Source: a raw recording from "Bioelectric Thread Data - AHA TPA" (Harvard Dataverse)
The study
The authors seed fibrin threads with human iPSC-derived cardiomyocytes (WTC-GCaMP6f line) plus, in the study's protocol, 5% human cardiac fibroblasts. The threads are meant to carry excitation between pieces of heart tissue. Fabrication conditions, including cell purity, are varied.

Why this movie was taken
It is one of several microscope videos of threads in culture, with purified or unpurified cardiomyocytes, on days 3, 5 and 7 after seeding. This one is purified, day 3. No stimulation is recorded, and whether a contraction blocker was used is not recorded. Top: green channel in grey (GCaMP6f; brighter = more calcium or more cells). Bottom: same field as smoothed dF/F against each pixel's 10th percentile, damped in dim areas; qualitative only, as the camera is non-linear and motion is not corrected. 306 frames, 66.7 ms apart (pairs averaged), 0-20.35 s, the whole recording, shrunk from 1920x1080; fixed contrast, gamma 0.7. Scale unknown; magnification differs between movies. Whole-field shifts may be stage or camera shake. The recording was not chosen for its content and may be uneventful.

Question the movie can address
Does calcium fluorescence in the unstimulated thread change over the recording, and if so where and when?

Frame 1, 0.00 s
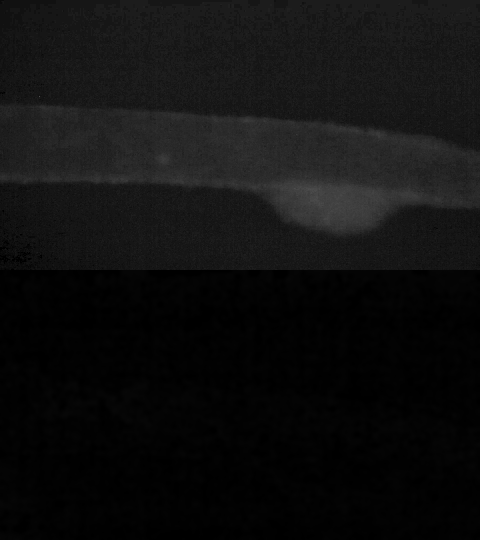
The tissue is a fibrin thread coated with human iPSC-derived cardiomyocytes, three days after seeding. The cells have probably attached around its surface, since the GCaMP6f signal is strongest along both margins, where a thin coat would be viewed edge-on. A brighter bulge on one flank is probably a thicker clump of cardiomyocytes that compacted together; more cells in the light path would make it bright without higher calcium in each one.

In such cells generally, an action potential opens L-type channels, the entering calcium triggers release from the sarcoplasmic reticulum, and cytosolic calcium rises to drive contraction before SERCA and the sodium-calcium exchanger clear it. iPSC-derived cardiomyocytes are immature and often depolarise spontaneously, and gap junctions can pass each beat to neighbours. With no stimulus recorded, the movie asks whether the thread fires by itself, and whether thread and clump fire together, in sequence or separately.

At this moment the tissue appears to be at rest, with calcium near its diastolic level: the thread and clump give only dim fluorescence, and dF/F is almost zero over both. One frame cannot distinguish a pause between beats from a silent tissue, and the faint baseline does not show that the cells are coupled.

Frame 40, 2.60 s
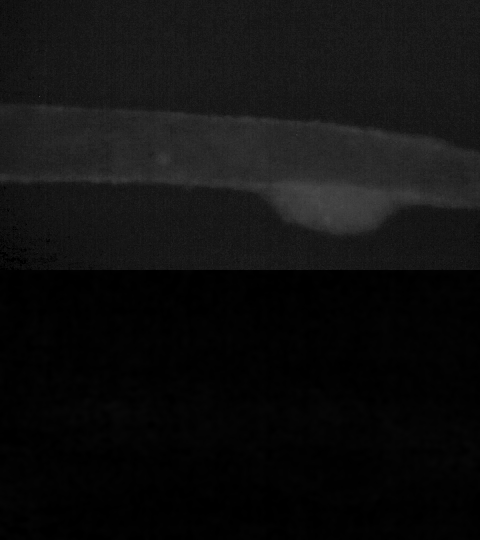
The thread and its clump stay at rest through these 2.6 s: dF/F remains near zero along the whole length, with only noise-level flicker, and neither the thread's outline nor the clump's shape shows a twitch. No synchronous calcium transient large enough to register is seen in the coat or the clump, so neither is visibly pacing the other.

In other iPSC-cardiomyocyte cultures, spontaneous beats often come every one to two seconds and each calcium transient lasts roughly half a second or more, so this quiet stretch is already longer than many beat cycles. Slow or irregular pacemaking is also common, however, so the tissue may simply be in a long diastole. Alternatively, the cells may be quiescent, or still recovering three days after seeding. Small transients in scattered single cells could be lost in this dim signal.

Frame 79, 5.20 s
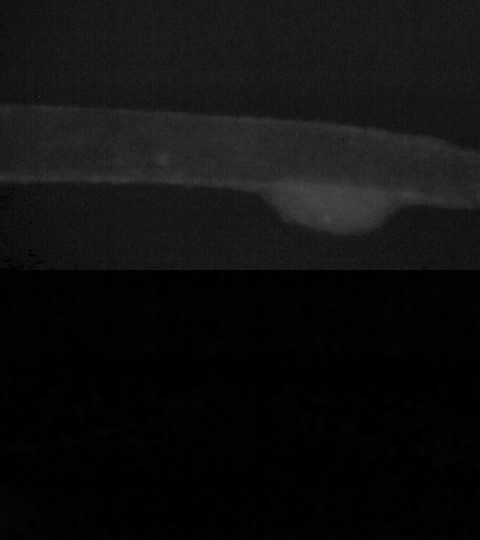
The cardiomyocytes on the thread and in the clump remain quiet. Over these further 2.6 s, dF/F stays within the flicker between neighbouring frames and neither margin nor clump twitches. A tissue-wide transient of the usual half second or more would be hard to miss here, so any coordinated rhythm now has a diastole longer than about 5 s, or there is none yet.

Because dF/F is measured against each pixel's own low level, this flatness shows steady calcium, not necessarily low calcium. Healthy cells resting between beats would look like this, but so would damaged cells holding a constant calcium load. Resting cells are probably the simpler reading, with pacemaker depolarisation too slow or weak to reach threshold, but the movie cannot yet separate the two. The silence also says nothing about coupling, since without a beat there is nothing to conduct.

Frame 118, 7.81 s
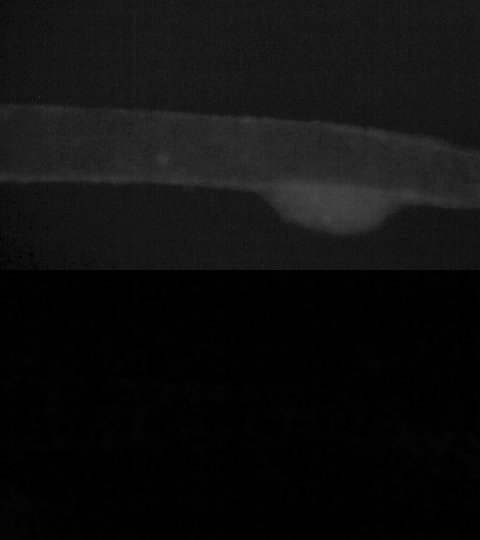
The thread and clump remain quiet, with no coordinated calcium transient in the coat or the bulge: dF/F stays at the flicker level and the margins hold still, so the silence now spans about 7.8 s. A contraction blocker, if one was present, could explain the stillness but not the flat calcium, because blockers such as blebbistatin act on myosin, downstream of the calcium release. The absence of beats therefore probably lies in excitation itself, with cells not reaching threshold, or in calcium handling too weak to register here.

A small bright spot on the thread, away from the clump, also keeps a steady signal. It may be a rounded cell or tiny cluster, bright because it is thick or because it holds a constant calcium load; its brightness alone cannot tell which, but it is not visibly flashing as a local pacemaker.

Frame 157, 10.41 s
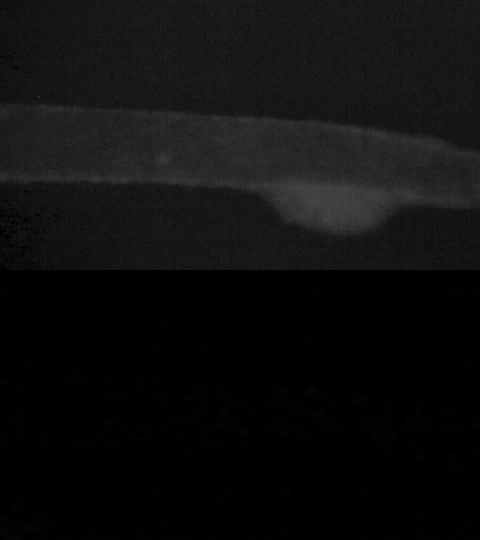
The cardiomyocytes still show no calcium transient: the coat, the clump and the small bright spot all hold steady through these 2.6 s, with dF/F at flicker level and no twitch, so the tissue has now been silent for about 10.4 s. Any coordinated rhythm would have to be slower than about six beats per minute, well below the usual spontaneous rate of iPSC-cardiomyocyte cultures, so quiescence now looks more likely than a pause between ordinary beats.

One possible reason is electrical load. If the cells are already coupled, a few pacemaking cells would lose their depolarising current to many resting neighbours and never reach threshold, most of all in a thick clump. If they are still poorly coupled, isolated cells could fire without recruiting the rest, and their weak signals might be missed. The movie gives no evidence for either; a paced recording would show whether these cells are excitable.

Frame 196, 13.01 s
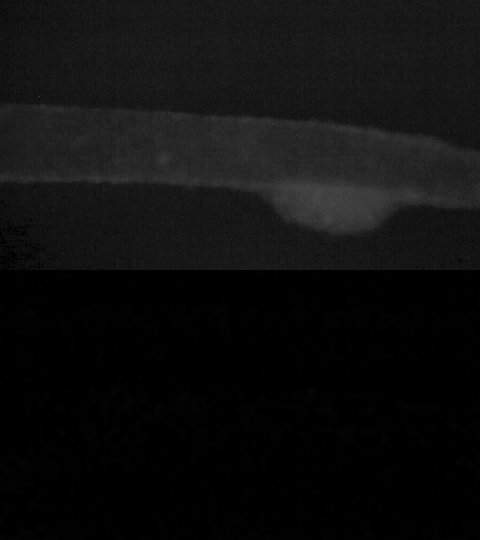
The cardiomyocytes stay quiescent, with no visible calcium change in the coat, clump or small bright spot. dF/F remains at flicker level and the margins do not twitch, extending the silence to about 13 s, so any regular tissue-wide rhythm would have to be slower than about five beats per minute.

The steadiness also bears on the damaged-cell alternative. Cardiomyocytes whose stores are overfilled often release calcium spontaneously, as local flashes or slow waves, and cells losing control of calcium can show a creeping rise. Neither appears here, which weakly favours a stable resting state over active calcium overload. It does not exclude cells that are already dead or leaky at a constant level, or small waves in single cells too dim to register.

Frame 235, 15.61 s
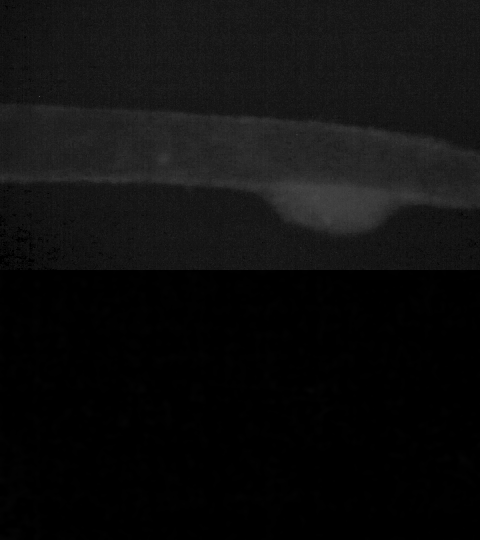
The cardiomyocytes on the thread and in the clump are still quiescent. Between 13.0 and 15.6 s dF/F shows only patchy flicker, the small bright spot keeps its level, and neither margin moves. The silence is now about 15.6 s, so any regular tissue-wide beat would have to be slower than about four per minute.

The clump gives the firmer negative, because its many cells supply more GCaMP6f signal. My earlier remark that a tissue-wide transient would be hard to miss was too strong for the dim coat, where dF/F is damped and a weak transient could escape.

Recent handling is another possible cause. Dissociation and reseeding commonly disrupt gap junctions and can quiet iPSC-cardiomyocytes for days, and purification may add stress. Day 3 could therefore fall within recovery, but this movie cannot show that; the day 5 and 7 recordings could test whether activity appears later.

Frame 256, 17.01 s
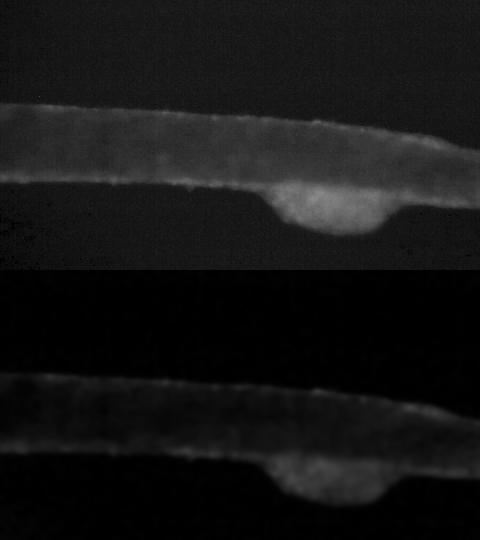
The cardiomyocytes fire: after about 16.8 s of silence, cytosolic calcium rises in the coat and the clump together. Both were still at baseline at 16.81 s, and by 17.01 s GCaMP6f is clearly brighter along both margins and throughout the clump, while the background stays dark. So fast and widespread a rise fits an action potential triggering sarcoplasmic calcium release, rather than a slow calcium wave or leak.

Near-simultaneous firing suggests that gap junctions already link clump and coat. The start site and direction are not resolved, so either could have led, or the beat could have entered from beyond the field. With no stimulus recorded it is probably spontaneous, though one event cannot establish a rhythm.

The small bright spot barely brightens and now blends into its surroundings, so it may be a non-responding cell or debris. My leaning toward quiescence was wrong: this was a long diastole in excitable tissue, and most of the cells are not dead or statically overloaded.

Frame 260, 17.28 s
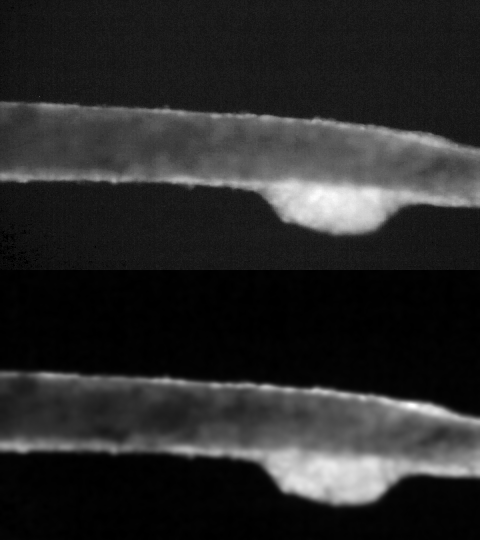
The cardiomyocytes are still on the upstroke of the same beat. Cytosolic calcium climbs in coat and clump together, and the face-on coat's steps up to 17.28 s are only slightly smaller than those just before, so release still clearly outpaces removal. No front travels along the thread: both margins and the clump brighten in parallel, so conduction across this field is too fast to follow at 67 ms per frame.

The rise has lasted at least 0.27 s, slow for adult ventricular cells. Immature iPSC-cardiomyocytes generally lack T-tubules (PMC10060306), so calcium entering at the surface must spread inward to trigger release; GCaMP6f's own lag adds to this. The face-on coat responds patchily, probably reflecting uneven cell cover, although dF/F is damped where signal is dim.

The whole thread also shifts away from the clump's side, by about 2% of its width, having stayed put through the long rest. A shift that starts with the calcium rise fits contraction pulling on the compliant fibrin, which would argue against full contraction block, although one small movement could still be shake.

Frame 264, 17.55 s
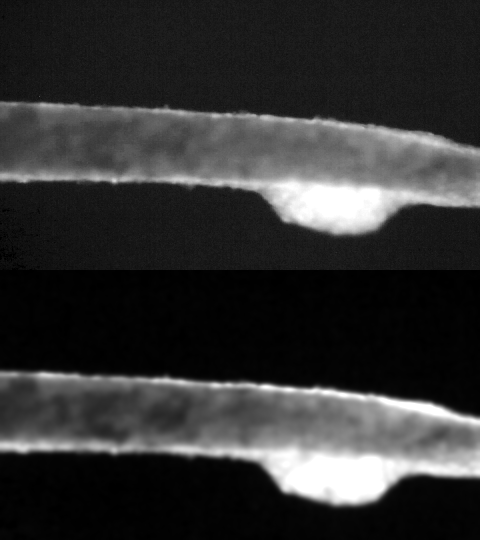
Cytosolic calcium is still climbing in the same beat, at least half a second after it began, so release and entry still exceed removal, though by a shrinking margin. GCaMP6f brightens steadily from 17.28 to 17.55 s in the clump, both margins and the face-on coat together, again without a travelling front. The clump and the thick strip of coat on the opposite margin reach the display ceiling by about 17.5 s, so any plateau there cannot be read.

GCaMP6f's lag alone is unlikely to explain so long a rise. A prolonged action potential may be keeping L-type channels open while immature stores release slowly and SERCA removes calcium weakly; cool medium would slow all of these. The long rest may also have left the stores well filled.

The thread barely moves now but does not spring back: it stays about 2% of its width away from the clump's side. A displacement held while calcium is high fits sustained contraction better than a momentary jolt, though it does not prove it. The darker coat patches stay in place, consistent with sparse cell cover.

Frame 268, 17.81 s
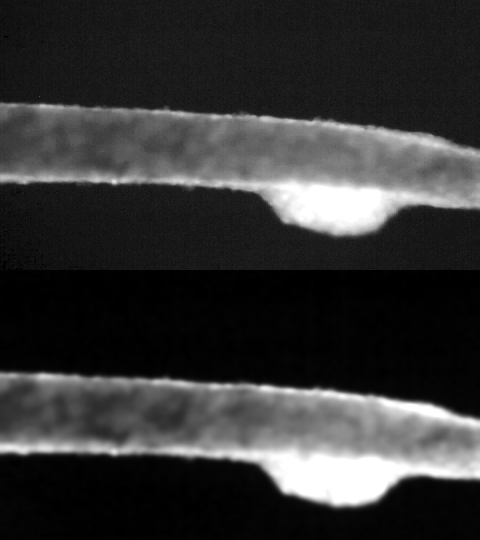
The cardiomyocytes are near the peak of the same beat, and none of the tissue has visibly begun to clear its calcium 0.8-1.0 s after onset. The face-on coat now gains little, while GCaMP6f still brightens modestly in the clump, where the saturated area spreads into its thinner flanks between 17.55 and 17.81 s. Release and calcium entry are therefore probably close to balance with removal in the coat. The clump may lag slightly, but its brightness and the camera's non-linearity make that comparison unsafe.

So late a peak fits the prolonged action potential and weak SERCA uptake suggested earlier, although the indicator's slow unbinding would also hide an early fall in calcium.

The thread and clump now move back toward the clump's side, undoing most of the earlier shift and nearing their resting position while calcium is still at its peak. The first displacement is therefore reversing before relaxation could explain it; contraction spreading or strengthening unevenly around the thread is one possibility, stage movement another. The shift also dims the margin away from the clump and brightens the one on the clump's side, so that difference should not be read as calcium.

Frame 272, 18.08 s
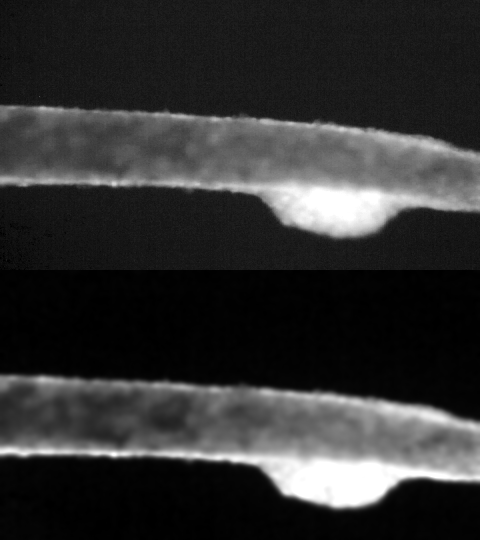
The cardiomyocytes have passed the peak of this beat and are starting to clear calcium, 1.1-1.3 s after onset. GCaMP6f dims gradually in the face-on coat, and the clump's saturated core shrinks until uneven cell texture shows through again. Clump and coat decline within the same few frames, with no recovery front, so the possible clump lag I raised at 17.81 s gains no clear support.

Repolarisation is probably closing L-type channels, letting SERCA and sodium-calcium exchange outpace entry and release. The shallow fall fits slow removal, though GCaMP6f's unbinding also slows it.

Thread and clump pass through their resting position at about 17.9 s and carry on, reaching about 3% of the thread's width toward the clump's side. The tissue thus moves in two opposite phases, the second gathering speed as calcium turns over. Force normally lags calcium, so a second, uneven pull is possible, and a simple one-way drift no longer fits. This movement exaggerates the dF/F loss at the margin away from the clump, including its thick strip; the dimming of the face-on coat and clump interior is the safer evidence of decay.

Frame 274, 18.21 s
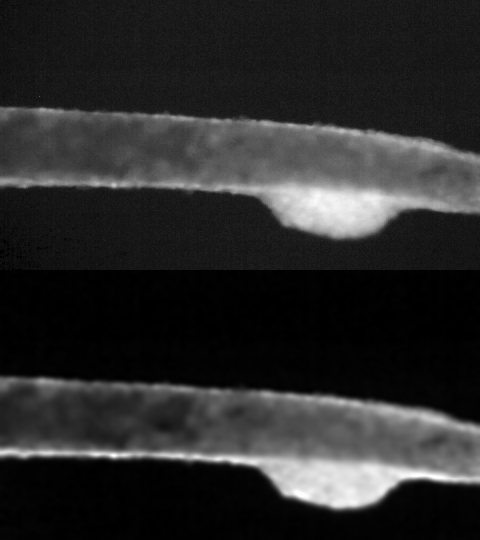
The cardiomyocytes are now clearing calcium faster, 1.2-1.4 s after the beat began. GCaMP6f dims in every frame from 18.08 to 18.21 s, in the clump, face-on coat and thick strip together, again without a recovery front. The whole clump interior drops below the display ceiling, so its decay can now be followed, though still only qualitatively. The shallow fall I described at 18.08 s was therefore the rounded start of decay, not proof of weak removal.

This steepening would follow if most cells have repolarised: entry and release end, leaving SERCA and sodium-calcium exchange largely unopposed. Electrical coupling would help synchronise that repolarisation, but similar cells excited together could also recover together. Calcium remains well above rest.

The thread now swings quickly toward the clump's side, to about 5% of its width beyond rest, keeping the margin there bright in dF/F despite the general decline. So the tissue moves fastest while calcium is already falling, as lagging force could produce; a return as calcium reaches baseline would favour contraction over stage movement.

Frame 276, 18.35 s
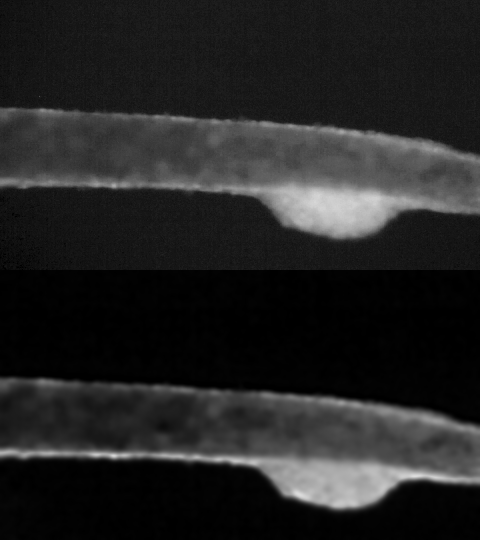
The cardiomyocytes keep clearing calcium, 1.3-1.5 s after the beat began and still well above rest. GCaMP6f dims at both steps from 18.21 to 18.35 s in the clump, the face-on coat and the margin away from the clump, with no part visibly recovering first. Clump cells therefore show no obvious handicap in removing calcium, although most of the light probably comes from their outer layers, so a poorly supplied core could be missed.

The fall is also uninterrupted. A prolonged action potential can let L-type channels reopen and trigger a second release, but no secondary rise appears here, which fits orderly repolarisation. The movie cannot divide removal between SERCA and sodium-calcium exchange; immature cells generally rely more on the exchanger than adult ones.

The thread's swing toward the clump's side slows sharply, reaching about 6% of its width. It has not yet returned, so contraction is favoured by the timing but not proven. The margin on the clump's side still looks bright in dF/F, probably exaggerated by that displacement.

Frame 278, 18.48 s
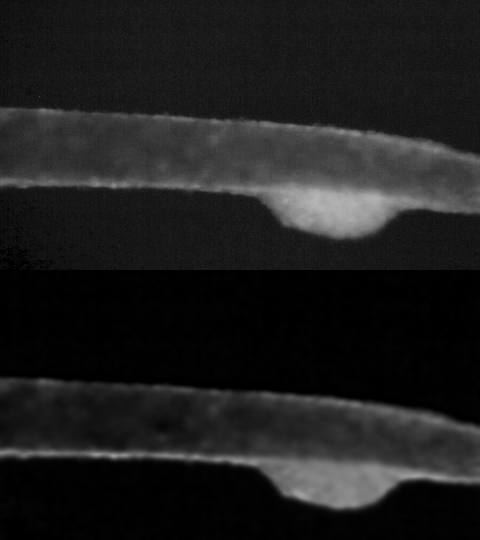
The cardiomyocytes are still pumping calcium out of the cytosol, 1.5-1.7 s after the beat began, and remain above rest. GCaMP6f dims at both steps from 18.35 to 18.48 s in the clump, the face-on coat and the margin away from the clump, with no pause or second rise.

Most of the coat dims in proportion, its brighter and darker areas keeping about the same relative contrast, so most patches probably differ in response size or cell cover rather than timing. One small patch near the clump is an exception: it stands out more as its neighbours dim, keeping nearly half its peak response when they keep little more than a third. It reached half-peak slightly late on the upstroke as well, by roughly one frame, so a few cells there were probably excited or released calcium a little late, as weaker local coupling might allow.

The thread has stopped moving toward the clump's side and only just begun to ease back. Force may outlast the calcium fall, since myofilaments release calcium and crossbridges detach with a delay. The margin on the clump's side still looks bright in dF/F, probably inflated by the displacement.

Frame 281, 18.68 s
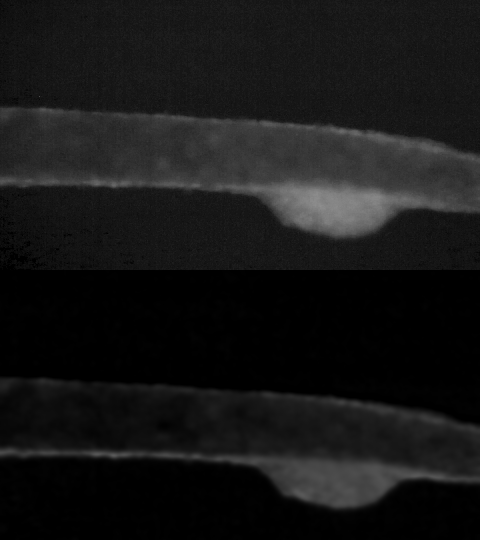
The cardiomyocytes are bringing cytosolic calcium back toward rest, now 1.7-1.9 s after the beat began, though it remains elevated. GCaMP6f dims at all three steps from 18.48 to 18.68 s in the clump, face-on coat and margins together. The clump's dF/F falls in fairly even steps to roughly half its displayed level, without a slow tail yet, so removal is still well under way.

SERCA is probably refilling the stores for the next beat while sodium-calcium exchange exports the calcium that entered. That exchange carries inward current, which in other cardiomyocytes can trigger an extra beat; no renewed rise appears here.

The thread has begun to recoil, giving back about a sixth of its displacement toward the clump's side. A return starting well after the calcium fall fits relaxation lagging behind calcium removal, with the fibrin pulling the tissue back. A small dark spot in the coat's dF/F lies beside a bright fleck: this is the earlier bright spot carried along with the thread, leaving its old position dim. Its excess over the surrounding coat is much what it was at rest, so it still looks like a cell or debris with little or no calcium response.

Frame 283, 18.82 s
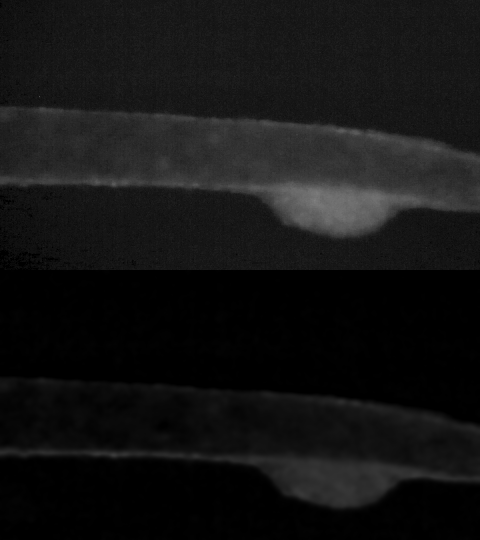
The cardiomyocytes are well into relaxation of their calcium signal, 1.8-2.0 s after the beat began, with the clump still above rest and the coat closer to it. GCaMP6f dims at both steps from 18.68 to 18.82 s in the clump, the face-on coat and the margin on the clump's side, without a second rise. The thread is moving during these steps, so the interior of clump and coat reports falling calcium more safely than the margins do. The coat's nearness to rest need not mean faster removal, since its dF/F is damped where it is dim.

As calcium falls, the inward exchanger current should weaken too, so an afterdepolarisation from this beat becomes less likely.

The recoil continues: the thread has now given back about a third of its displacement, in step with the fading calcium signal, which favours elastic return as force relaxes over drift. The dark dF/F spot persists beside the bright fleck because the fleck is still displaced with the thread. The fleck's brightness above the coat has hardly changed, so it remains probably a non-responding cell or debris.

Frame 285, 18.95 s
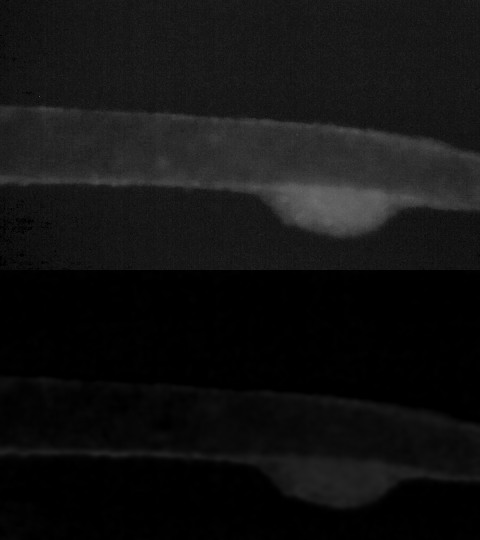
The cardiomyocytes are in the late part of calcium recovery, 1.9-2.1 s after the beat began, with the face-on coat now close to rest and the clump still somewhat above it. GCaMP6f dims at both steps from 18.82 to 18.95 s in the clump, coat and the margin on the clump's side together, with no renewed release.

The transient has therefore outlasted the half-second benchmark I used at 2.60 s roughly fourfold. Part of this may come from the preceding rest: in many cardiac cells, long diastoles lengthen the action potential and let the stores fill. Immaturity or cool medium could do the same, and a single beat cannot separate these causes.

The thread keeps returning steadily and is now about halfway back from its furthest position. The remaining displacement probably explains why the margin on the clump's side is brighter in dF/F than the coat beside it, rather than slower calcium removal there. A smooth return alongside calcium recovery makes relaxation after contraction the likelier reading, although a stage movement could look the same.

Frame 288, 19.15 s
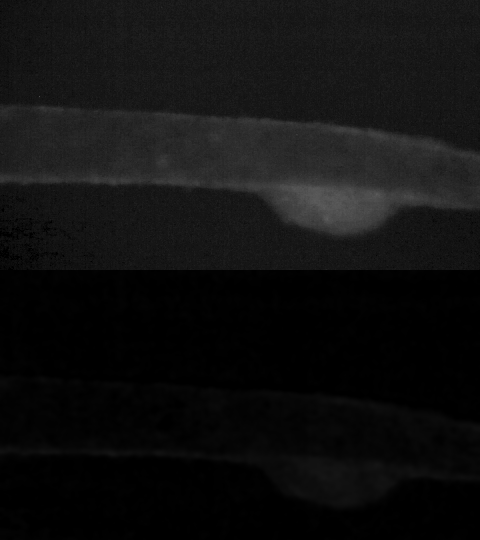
The cardiomyocytes have almost finished clearing calcium from this beat, 2.1-2.3 s after it began. GCaMP6f dims through each frame from 18.95 to 19.15 s in the clump and the margin on its side. The face-on coat is now barely above baseline in dF/F, and the clump keeps only a faint excess. No part relapses or fires separately, so the tissue is returning to diastole together, with most of the released calcium probably back in the stores or exported.

The thread, clump and bright fleck go on returning together, away from the clump's side, and have now recovered about three quarters of the displacement. A return as calcium nears rest is what I said would favour contraction, with force relaxing after calcium falls and the fibrin recoiling. It is a single cycle of movement, however, so stage movement is not formally excluded. The return also removes some of the displacement excess on the clump-side margin, so dimming there is not purely calcium.

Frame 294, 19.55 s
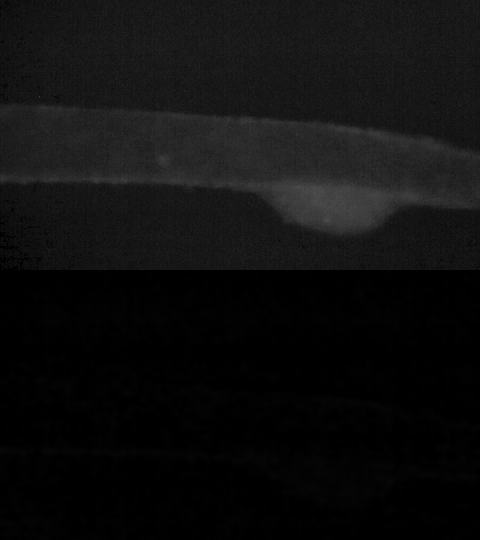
The cardiomyocytes have essentially returned to diastole, 2.5-2.7 s after the beat began. GCaMP6f fades in ever smaller steps from 19.15 to 19.55 s, leaving only traces of dF/F in the clump and along the margins. Because dF/F is measured against each pixel's own low level, this return means calcium is back close to its level before the beat. The cells therefore remove what they release, if slowly, and one beat leaves no obvious calcium load. The shrinking steps fit pumps and exchanger slowing as their substrate runs down, although GCaMP6f's unbinding contributes.

The thread, clump and bright fleck continue their slight return away from the clump's side. A gradual return that follows the calcium decline makes relaxation after contraction more likely than steady drift, though a single slow stage movement is not excluded. No second beat or local afterflash appears, so the rhythm remains unknown.

